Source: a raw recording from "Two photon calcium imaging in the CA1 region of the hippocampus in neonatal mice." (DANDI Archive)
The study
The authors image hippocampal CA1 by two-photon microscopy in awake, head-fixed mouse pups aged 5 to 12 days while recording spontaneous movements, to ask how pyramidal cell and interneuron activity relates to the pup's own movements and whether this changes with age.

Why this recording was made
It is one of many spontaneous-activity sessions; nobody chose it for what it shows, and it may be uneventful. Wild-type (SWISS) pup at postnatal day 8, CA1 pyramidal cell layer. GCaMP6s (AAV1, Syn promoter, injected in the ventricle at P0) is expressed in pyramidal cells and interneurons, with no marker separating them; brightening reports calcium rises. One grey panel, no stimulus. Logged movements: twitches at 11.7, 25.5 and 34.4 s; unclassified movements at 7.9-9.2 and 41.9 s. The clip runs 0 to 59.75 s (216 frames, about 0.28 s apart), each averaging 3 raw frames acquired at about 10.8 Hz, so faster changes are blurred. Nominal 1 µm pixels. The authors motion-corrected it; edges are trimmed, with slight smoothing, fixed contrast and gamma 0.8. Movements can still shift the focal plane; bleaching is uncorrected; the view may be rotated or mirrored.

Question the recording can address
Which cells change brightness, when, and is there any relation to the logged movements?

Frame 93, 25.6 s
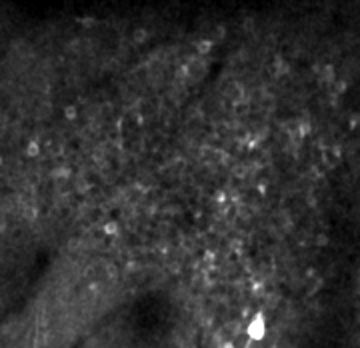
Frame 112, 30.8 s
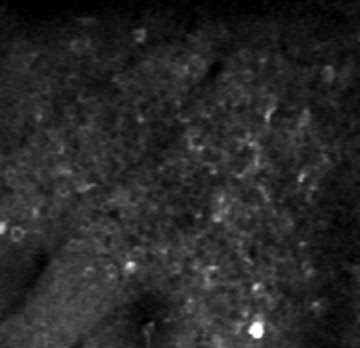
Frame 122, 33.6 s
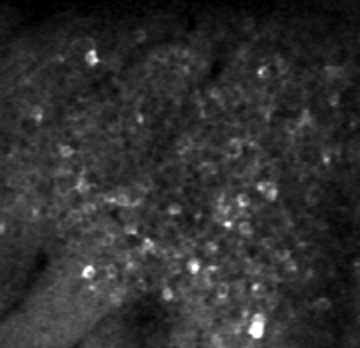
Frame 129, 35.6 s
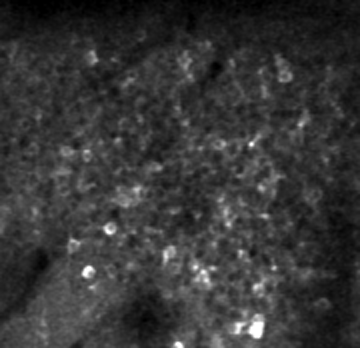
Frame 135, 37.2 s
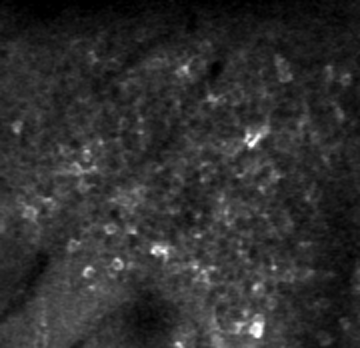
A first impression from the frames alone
One neuron stays saturated for over 11 s while its processes fade, then recovers and fires again. Seen: the soma begins to rise at 24.7 s, before the 25.5 s twitch, and saturates by 25.0 s with calcium in its processes. The processes fade by about 30 s while the soma stays saturated, although most cells in the field decay within seconds. The saturated area shrinks near 37 s, a ring with a dark nucleus returns by 38.6 s, and smaller rises follow. Inference: the mismatch between soma and processes suggests slow somatic clearance, release from internal stores, or continued spiking with little dendritic calcium. Clipping hides any fluctuation at the top. The plateau also overlaps the possible focal excursion, so a changed depth could prolong the apparent plateau, but not easily explain the abrupt onset with lit processes.

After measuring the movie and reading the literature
A neuron's long bright spell is partly clipping
A nerve cell in a baby mouse's hippocampus lit up suddenly, and its cell body stayed bright for about eleven seconds after its thin branch had faded in about five, partly because the picture cuts off high brightness and partly because the cell body really stopped fading for about five seconds.

What could not be tested comes first: this file has no unclipped data, no spikes and no depth signal, so the true peak and the cause of what follows are inference, from one event in one cell.

The event is real, but "saturated for over 11 s" merges three phases. Around 25.0 s, before the logged 25.5 s twitch, a large soma in the CA1 layer jumps past the display ceiling and a thin process leaving its base lights up. Clipping lasts 12.5 s in total; nowhere else in the field exceeds 2.8 s. Yet the clipped area shrinks from 201 to 73 pixels between 25.6 and 31.7 s while the rim decays with a time constant of 3.2-3.4 s. This phase is a very large decaying transient with its top cut off by the display. It is at the slow end of 178 transients in the field (95th percentile 4.2 s); the fitted soma value, 4.6 s, is beyond that.

The decay then stops. From 31 to 36 s the soma holds near 37% of its reconstructed peak (25% by rim pixels alone), then falls with a time constant of 2.8 s. The shelf starts while the field is dimmest and has the soma's shape. Averaging three raw frames (0.28 s), slight smoothing and gamma cannot create five flat seconds; clipping created the flat top before 31 s, and the shelf lies close enough to the ceiling that its fine structure is unreliable. Lateral registration is stable, but movements at 34.4 and 41.9 s briefly dim the soma, and one static spot is 15% dimmer after 37 s, so a depth change may contribute to the shelf's end. Weak continued spiking is the simplest account.

The soma-process mismatch is confirmed for 31.1-33.2 s: the process reads 3±10 where proportional scaling predicts about 235; at 35-36.2 s it reads 95±23. It looks ordinary: the process is also dark in two of two later events of this cell, and in the one usable control neuron the process signal falls first, although that ratio later rebounds and its soma was partly clipped. Faster decay in dendrites than somata is published for GCaMP6s (PMC6974354). Axon or dendrite, pyramidal cell or interneuron, is undecided.

Elevations of 8-16 s occur in three other cells here and in three of five other movies, from two pups; most rise more slowly, and processes were not measured there. The source-paper passages I read do not report this event.

In short: clipping of one giant transient, plus a five-second somatic shelf, best read as weaker ongoing activity. Raw frames 5696-6343 would settle the trace shape; only electrical recording would settle the cause.

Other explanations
1. Pure exponential decay plus clipping. About 10%. For: accounts for 25-31 s. Against: flat shelf and re-rise at 31-36 s.
2. Slow somatic clearance or indicator saturation. About 8% alone. For: early soma tau 4.6 s against process 2.4 s. Against: the same cell falls with tau 2.8 s after 36 s, and slow clearance alone does not give a flat shelf.
3. Store release or a somatic depolarised plateau. About 6%. For: flat soma with silent process at 31-33 s. Against: process reads 95±23 at 35-36.2 s and is silent in smaller events too; nothing separates this from weak spiking.
4. Depth shift. About 4%. For: brief dips at the 34.4 and 41.9 s movements; one static spot 15% dimmer after 37 s, so it could add to the shelf's end; a small depth change could hide a thin process. Against: no step in the spots large enough for the soma's fall from about 1750 to 660 units; no logged movement at 31 or 36 s.
5. Overlapping neighbour or neuropil. About 2% for the whole shelf. For: population and left neighbour brighten at 33-36 s. Against: the shelf has the soma's shape and is present at 31-32 s, at a field minimum.

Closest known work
Nearest: PMC6974354 (opened, passages). GCaMP6s in adult V1 layer 5: rise and decay slower in soma than dendrites; about 40% of somatic transients fade before the apical tuft. Same: process fades before soma, small somatic events miss it. Left as new: only an instance in a P8 CA1 cell, with a 5 s somatic shelf (n = 1).
PMC6428725 (opened, passages): CA1 interneurons in awake mice; large somatic events reach proximal dendrites, amplitude declines with distance. Differs: GCaMP6f, locomotion.
PMC12483510 (opened, passages): adult CA1 pyramidal cells with large, often prolonged somatic transients; soma only.
PMC13247236 (opened, passages): adult CA1 'plateau-like' calcium events; soma only.
PMC7438055 DeepCINAC (opened, passages): same type of P5-16 CA1 movies; cell types differ in dynamics and transients sum.
PMC9762703 (opened, passages): neonatal CA1 network bursts, population level.
PMC11630621 (abstract only): plateau potentials independent of the apical dendrite in prefrontal slices; a lead for rival 3.

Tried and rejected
Never-clipped rim pixels with a one-sided flank: goes strongly negative after 33.5 s because the flank includes a neighbour that lights up; unusable for the shelf.
First process trace with global background was offset-prone; replaced by a traced path with local flanks.
Fit on soma pixels alone fails while all are clipped; joint soma and rim fit used.
Apex region as a dendrite: rejected, a second round profile lies there.
Second control neuron (y228, x29) failed, no pixels selected.
Laplacian sharpness at the movement times showed no clear defocus step; it was not printed at the 31 and 36 s shelf edges.
Correction to my first draft: the three other movies come from two pups, not three.
Searches for neonatal long-lasting single-cell plateaus found no matching case.

